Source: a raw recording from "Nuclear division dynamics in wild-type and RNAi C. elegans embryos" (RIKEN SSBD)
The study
A collection of 3D time-lapse DIC recordings of early C. elegans embryos, either wild type or with one gene silenced by RNAi, made to measure nuclear division dynamics.

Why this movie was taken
It is one recording of many, and was not chosen for what it shows, so it may be uneventful. The embryo was treated with RNAi of par-3 (F54E7.3), a cell polarity gene; the same record lists a second par-3 RNAi embryo and four wild-type (N2) embryos. Imaging is label-free DIC, so there is no fluorescent marker and grey levels reflect optical relief. The six panels are six focal planes of the same embryo, 3.5 µm apart, in reading order (left to right, top row first); a nucleus can pass from one panel to the next. Scale 0.158 µm per pixel. There are 180 frames, 40 s apart, from 0 to 119.3 min of recording; time since fertilisation is not recorded and anterior is not marked. Each frame was shrunk and divided by its median brightness, so overall brightness changes over time cannot be interpreted. 21 frames are missing from this copy and are black. Only six planes are shown, so events between or outside them may be missed.

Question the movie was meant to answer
When, where and in what order do nuclei and cells divide in an early embryo after par-3 RNAi, and how does this compare with wild type?

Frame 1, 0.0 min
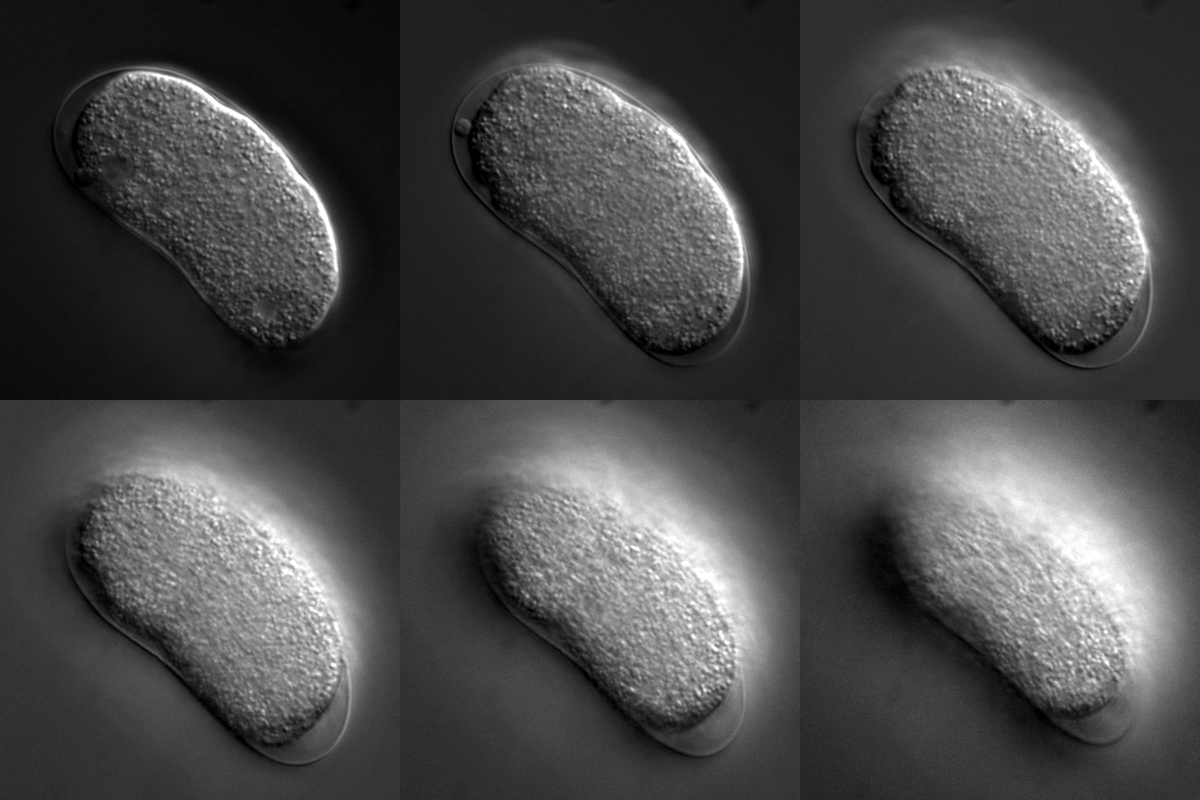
This is a one-cell C. elegans embryo, a fertilised egg packed with yolk granules inside a rigid eggshell. DIC shows nuclei only as smooth areas that exclude the granules. In wild type, the sperm-derived centrosome cues actomyosin to flow toward the future anterior. This flow carries PAR-3, PAR-6 and PKC-3 there, while PAR-1 and PAR-2 occupy the posterior. That polarity pulls the first spindle off-centre, giving a large AB and a smaller P1. AB then divides before P1, and the P1 spindle rotates onto the long axis. PAR-3 anchors the anterior complex, so its loss is known to give more equal, more synchronous divisions, often with both two-cell spindles lying along the long axis. The recording tests whether this embryo does the same.

The zygote is still undivided, with no furrow crossing it and no spindle visible. A small round body in the gap under the shell at one end is probably a polar body, which would make that end the likely anterior. The shallowest plane shows a faint clearing near that end and another near the opposite end, probably the oocyte and sperm pronuclei before they migrate together. Slight undulations along one flank may be cortical ruffling, but one frame cannot show whether the cortex is contracting, and the strength of the knockdown is still unknown.

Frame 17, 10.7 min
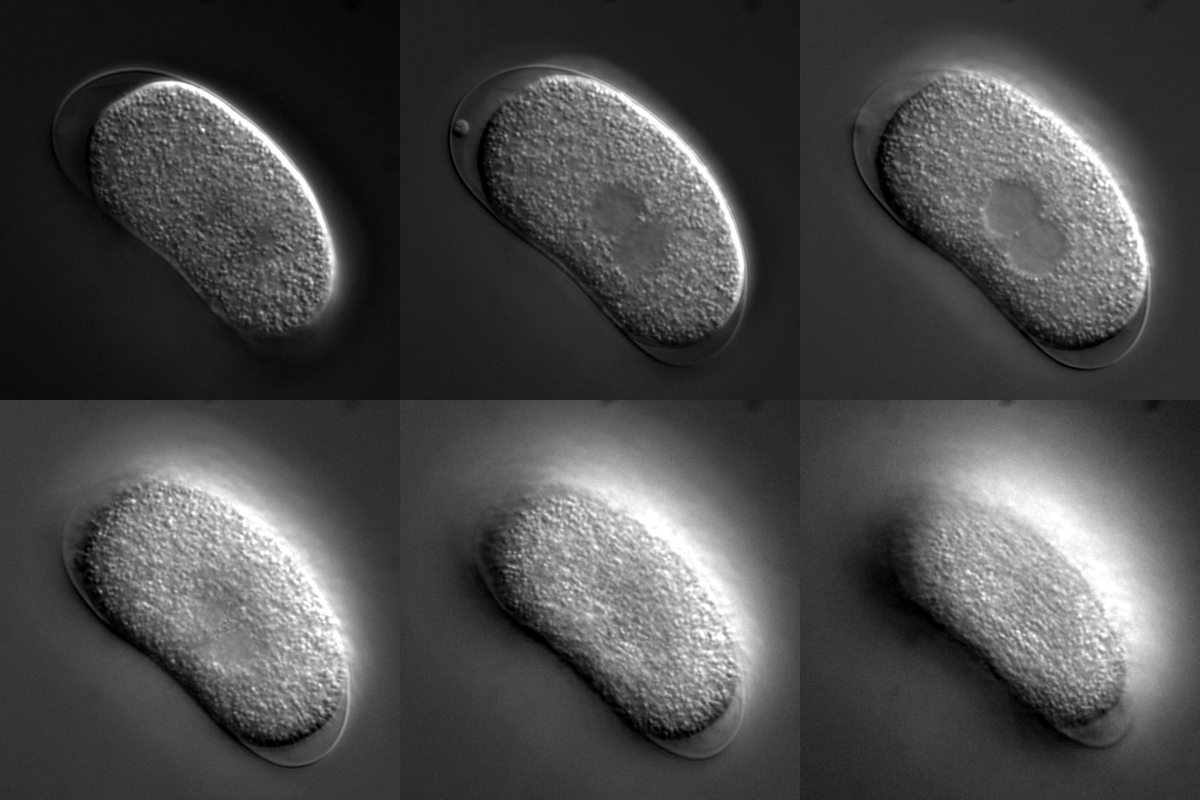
The zygote has completed a round of cortical contraction and brought its two pronuclei together, which combines the parental genomes for the first mitosis. Its cortex was already pinched on both flanks by 1.3 min, anterior of mid-length: about 40% of the length from the anterior on the concave flank and 25% on the convex one. The concave furrow then deepened and settled near mid-length by 3.3-4.0 min, while the convex notch became shallower and returned at 5.3 min. By 8.0 min the cortex had relaxed without dividing the cell, so this was pseudocleavage; in other work this furrow forms where myosin-rich anterior cortex meets myosin-poor posterior cortex [PMC9799973]. The ruffling suggested earlier is therefore supported. PAR-3 loss has been reported to weaken this furrow, so its depth could mean partial knockdown or retained contractility.

The oocyte pronucleus set out from the polar-body end, supporting that end as anterior, while the sperm pronucleus left the posterior. Each covered about 11 µm from 5.3 min, probably drawn by dynein and sperm-aster microtubules. They now touch just past mid-length, at about 54% of the length, their outlines intact. In two wild-type embryos of the same set they come to lie about two-thirds of the way back, so this fits weakened polarity but does not prove it.

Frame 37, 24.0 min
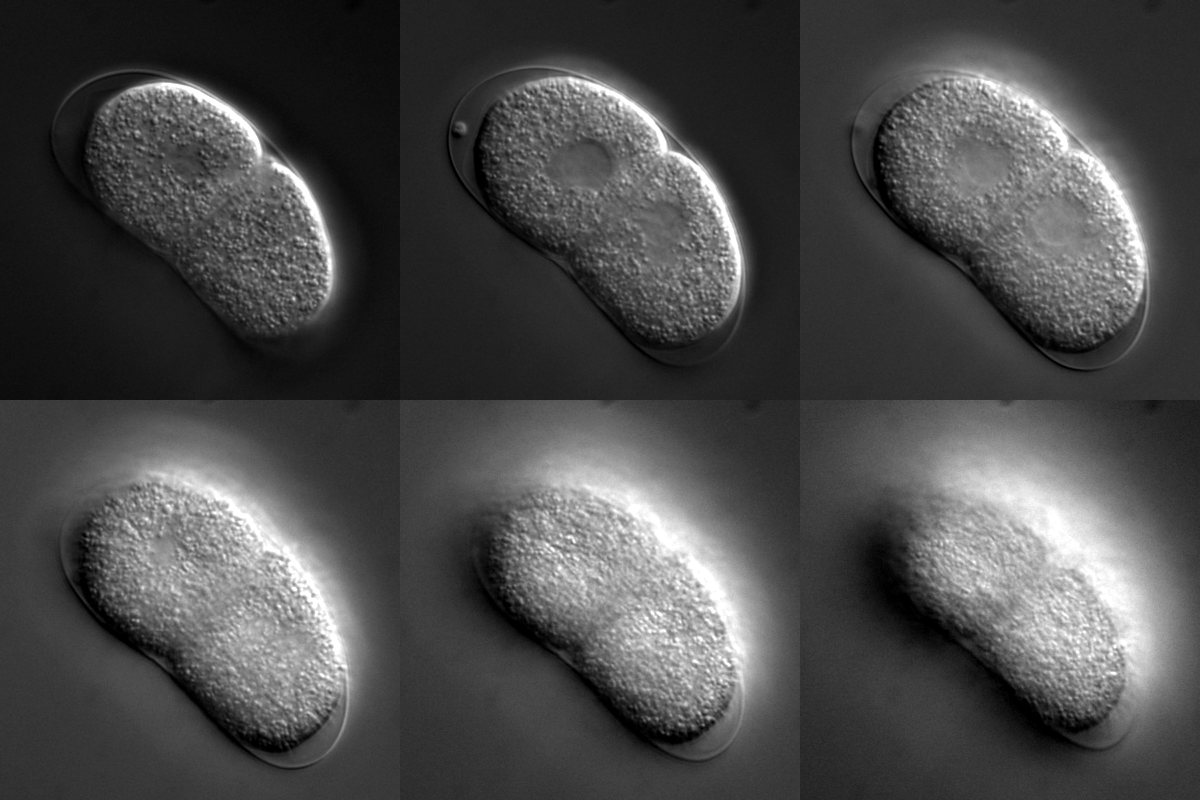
The zygote has finished its first mitosis and cytokinesis, and the division is nearly equal. By 12.7 min the joined pronuclei had moved forward to the cell centre and turned, so that they lay across the cell and at different depths; centring also occurs in par-3 mutants [PMC2686839]. In other work, microtubule pulling causes this turn and aligns the centrosomes with the long axis. The nuclear outlines were gone by 15.3 min, marking mitotic entry. By 17.3 min two granule-free areas, probably spindle poles, were spread along the long axis around mid-length, with yolk lined up radially near them, presumably by astral microtubules.

The cleavage furrow has opened by 20.0 min and bites most deeply into the convex flank at 20.7 min; a boundary crosses the cell by 22.0 min. Only its first onset is hidden, in the gap after 18.0 min. The furrow cuts at about 49% of the length, and AB fills roughly 46-53% of the profile in each plane, where wild-type AB is clearly larger. A centred spindle and near-equal daughters fit loss of PAR-3-dependent asymmetric pulling. Both cells now hold round nuclei of similar size, so both are in interphase; their next mitotic entries will test synchrony.

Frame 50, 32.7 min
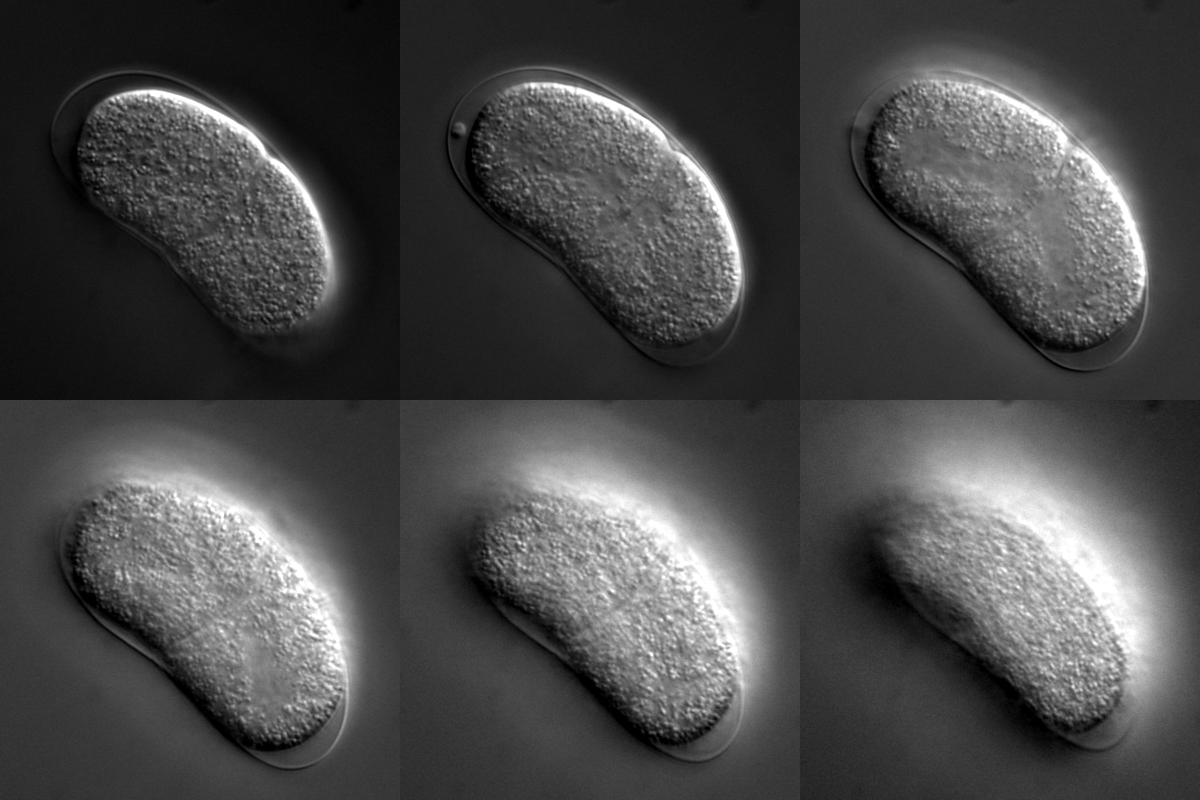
Both cells have entered mitosis at almost the same time, and their spindles lie along the embryo's bent long axis. Both nuclei are still round and intact at 29.3 min. At 30.7 min AB's outline is already dissolving while P1's nucleus remains round, and by 31.3 min both outlines have gone, leaving diffuse granule-free areas. AB therefore leads P1 by only about one 40 s frame, where the wild-type lag is roughly 2 min [PMC7859328]. At 32.7 min each cell holds a similarly elongated clear zone, probably a spindle in or near anaphase, whereas wild-type P1 would be expected to trail AB. Neither cell has a new furrow yet.

In wild type, the AB spindle lies transverse and only P1's turns onto the long axis. The lengthwise AB spindle therefore strongly supports effective PAR-3 loss, probably because cortical pulling by dynein now rotates both centrosome pairs. The embryo has also lengthened slightly, and the notch between the cells is nearly gone, probably as the spindles elongate and press the cells together inside the shell.

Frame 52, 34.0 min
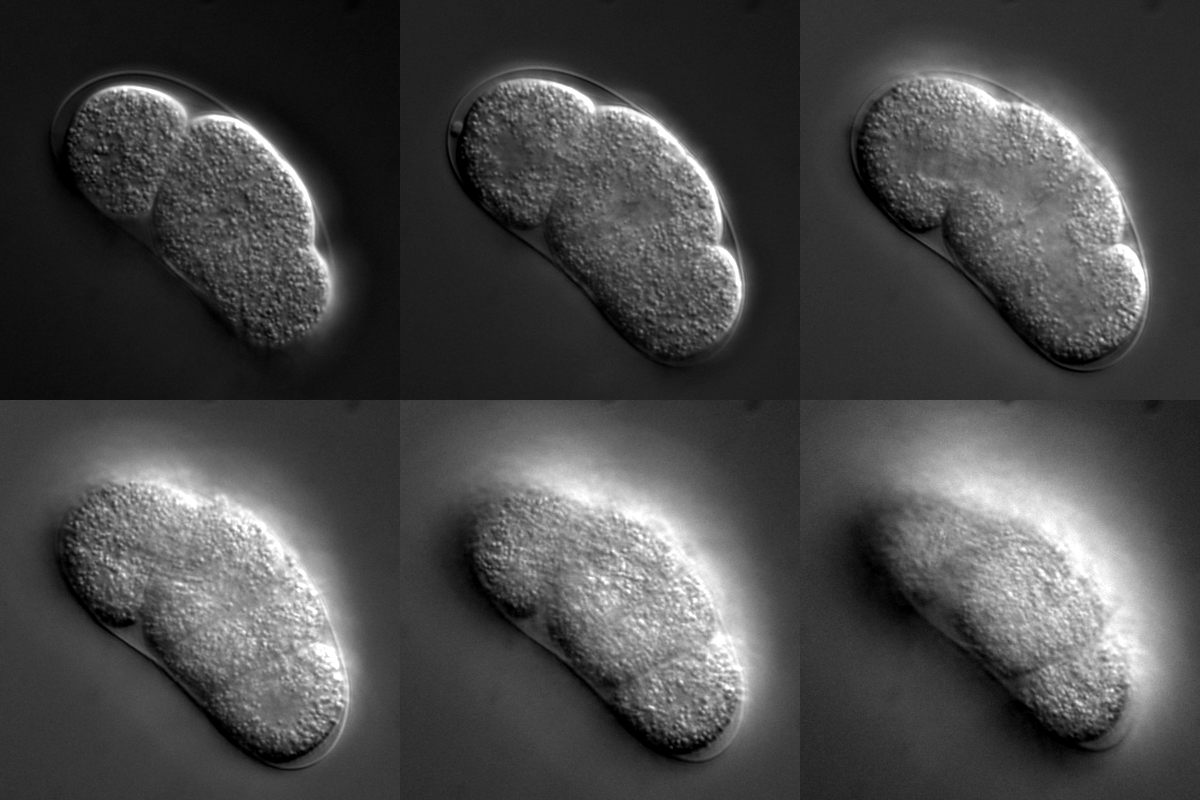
Both cells have moved from anaphase into cytokinesis, with AB slightly ahead. By 33.3 min AB was pinching, most deeply on the concave flank, while P1 showed no clear furrow. By 34.0 min P1 has notched its convex flank, and a boundary crosses it in the deepest planes. P1 therefore trails by roughly one 40 s frame, whereas the wild-type lag is usually about two minutes. This supports near-synchrony, as expected when PAR-3 loss evens out the cell-cycle regulators.

Both furrows cut across the embryo's long axis, confirming that both spindles lay lengthwise. Each closes unevenly: AB looks cut through in the shallowest plane but still joined by a clear midzone deeper down. In other work, actomyosin rings ingress asymmetrically like this, with anillin and septins concentrating contraction on one side. The outer daughters now press closer to the shell ends, probably because elongating spindles and rounding daughters need more length. If both furrows finish, four cells should initially lie in a row.

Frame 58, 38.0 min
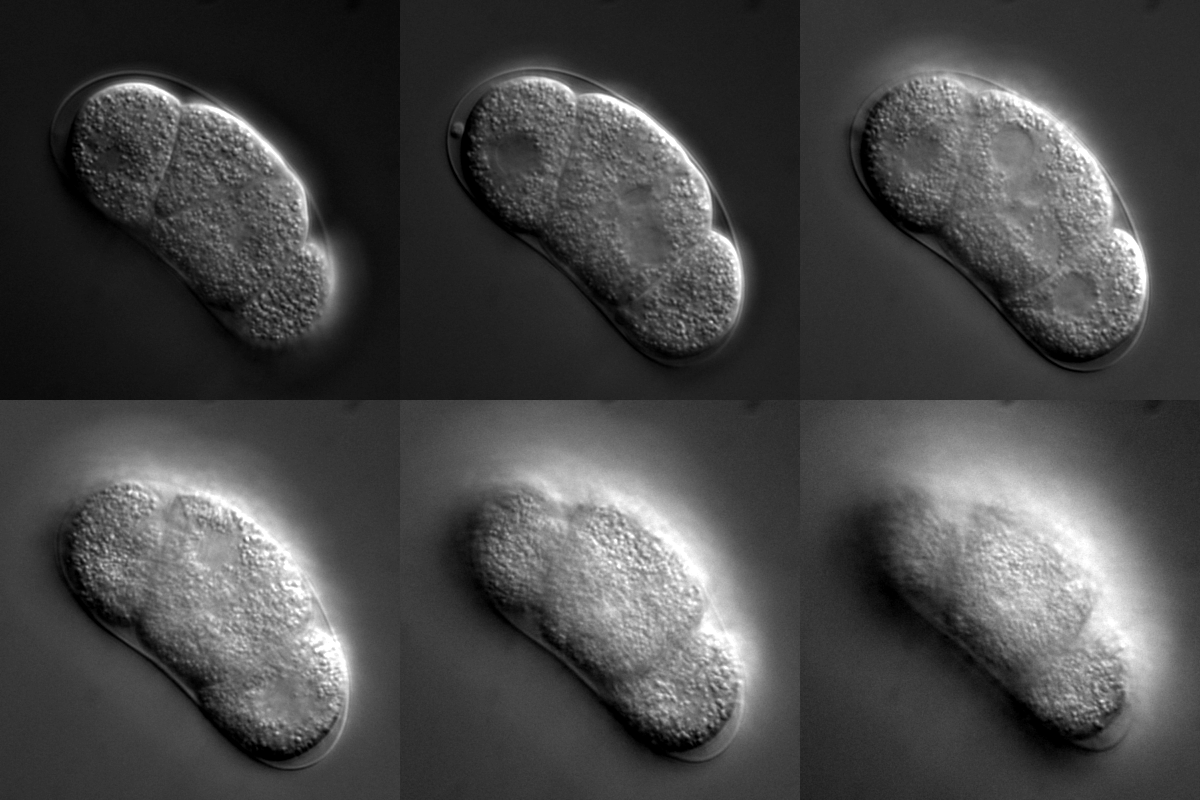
Both cells have finished cytokinesis and left mitosis, making a four-cell embryo whose daughters lie mostly in a row, as the lengthwise spindles predicted. The P1 furrow crosses the cell by 35.3 min, and by 36.7 min the AB boundary also spans the mid-depth plane where its daughters were still joined. The AB notch then becomes shallower as the new neighbours flatten together, probably through relaxation of mitotic rounding and cadherin adhesion. Wild-type embryos instead form a rhomboid.

Envelopes are re-forming around the decondensing chromosomes. The outer AB daughter has a round nucleus by 36.0 min, while the outer P1 daughter's is crisp only by 38.0 min. That suggests a small AB lead, although nuclear drift between planes could exaggerate it. The inner AB daughter also has a rounded nucleus, whereas the inner P1 daughter shows an irregular clear zone, probably a re-forming nucleus with its centrosome region. The inner cells seem to overlap in depth, so their boundary is hard to trace and their relative sizes remain uncertain.

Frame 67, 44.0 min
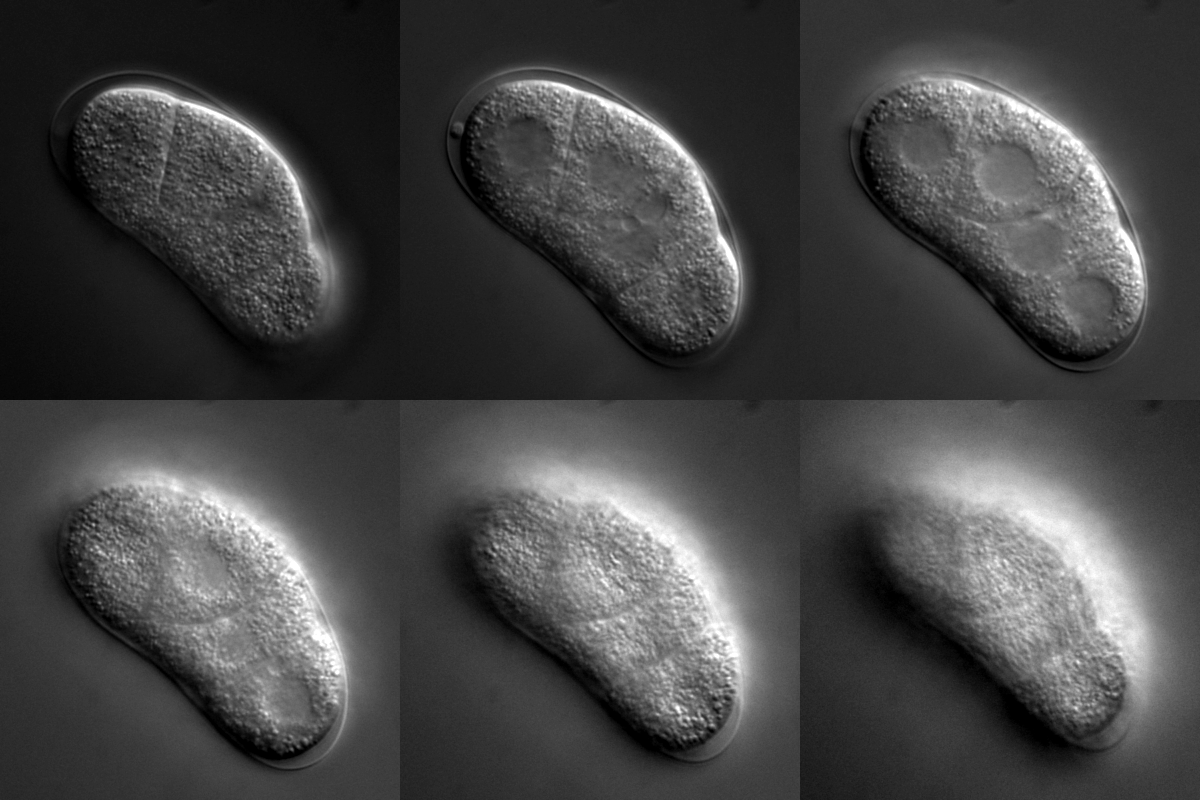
All four cells are now in interphase, rebuilding and enlarging their nuclei for the next cycle. The inner P1 daughter's irregular clear zone has become a rounded nucleus, supporting the earlier re-forming reading, and by 44.0 min all four granule-free nuclei are visible together at mid-depth. In other work, this growth comes from chromatin decondensation and import through nuclear pores, usually alongside DNA replication, which DIC cannot show. All four outlines remain intact, so no cell has visibly entered mitosis, and synchrony in this cycle is still untested.

The cells have also flattened together: by 41.3 min the notches had become shallow, probably because cortical tension fell after cytokinesis while cadherin adhesion widened the contacts.

The boundary between the two inner cells is clearer, with the inner AB daughter bulging toward the inner P1 daughter. It seems to slant through depth, so these cells probably overlap within the confining shell rather than forming a strict row.

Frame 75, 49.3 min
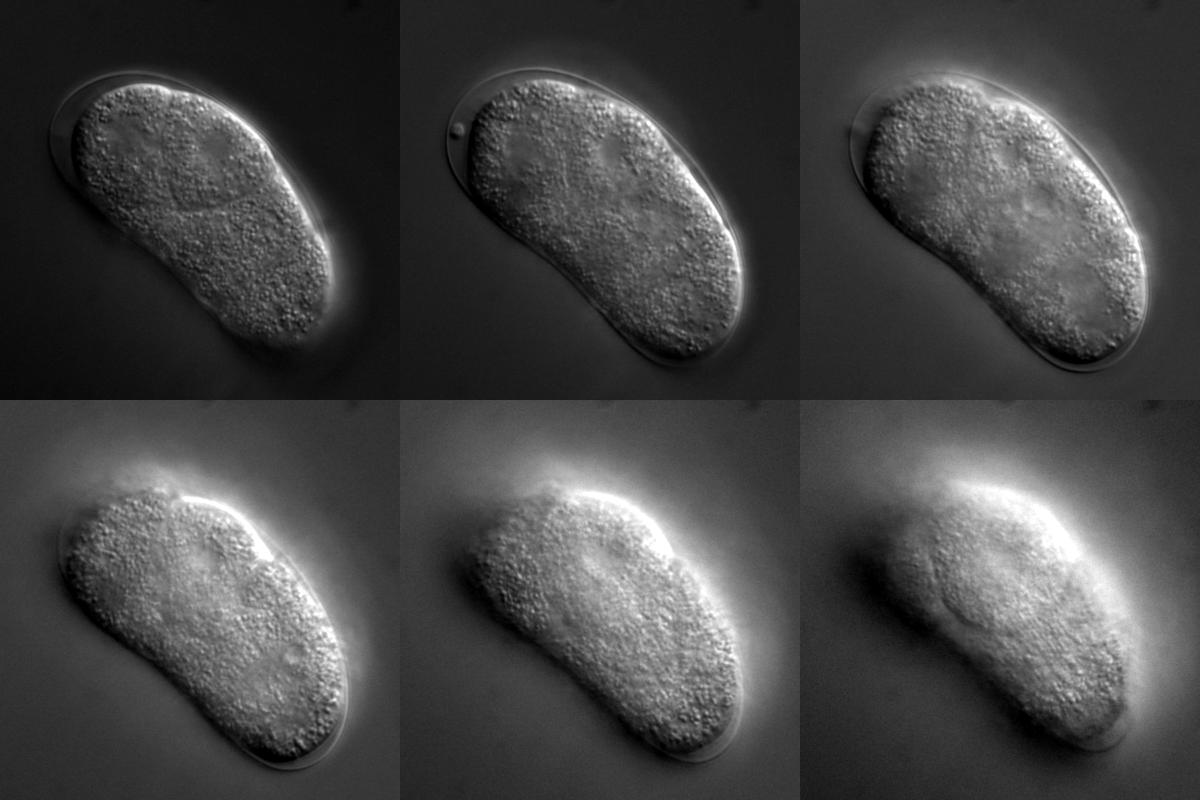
All four cells have entered mitosis within about two minutes of each other, extending the near-synchrony of the previous cycle. At 46.0 min every nucleus was still intact. The outer AB daughter's outline is fading by 46.7-47.3 min and the inner AB daughter's becomes irregular at 47.3 min, while both P1 daughters still hold round nuclei. By 48.0 min the P1 daughters' outlines are blurring too, and by 48.7 min all four have dissolved into diffuse granule-free areas, probably as CDK1 activity disassembled the envelopes and spindles formed. The AB lineage therefore still leads, by about a minute, although drift between planes limits the exact figure. In wild type the two AB daughters enter together, EMS follows, and P2 trails by several minutes, so the absence of a long P1-side delay fits loss of PAR-3-dependent timing differences.

The cells are also shifting against one another. By 49.3 min a rounded cell, probably the inner AB daughter, bulges from the convex flank in the deeper planes, perhaps from mitotic cortical stiffening within the confining shell. Spindle orientations are not yet readable, and no new cleavage furrow is clear.

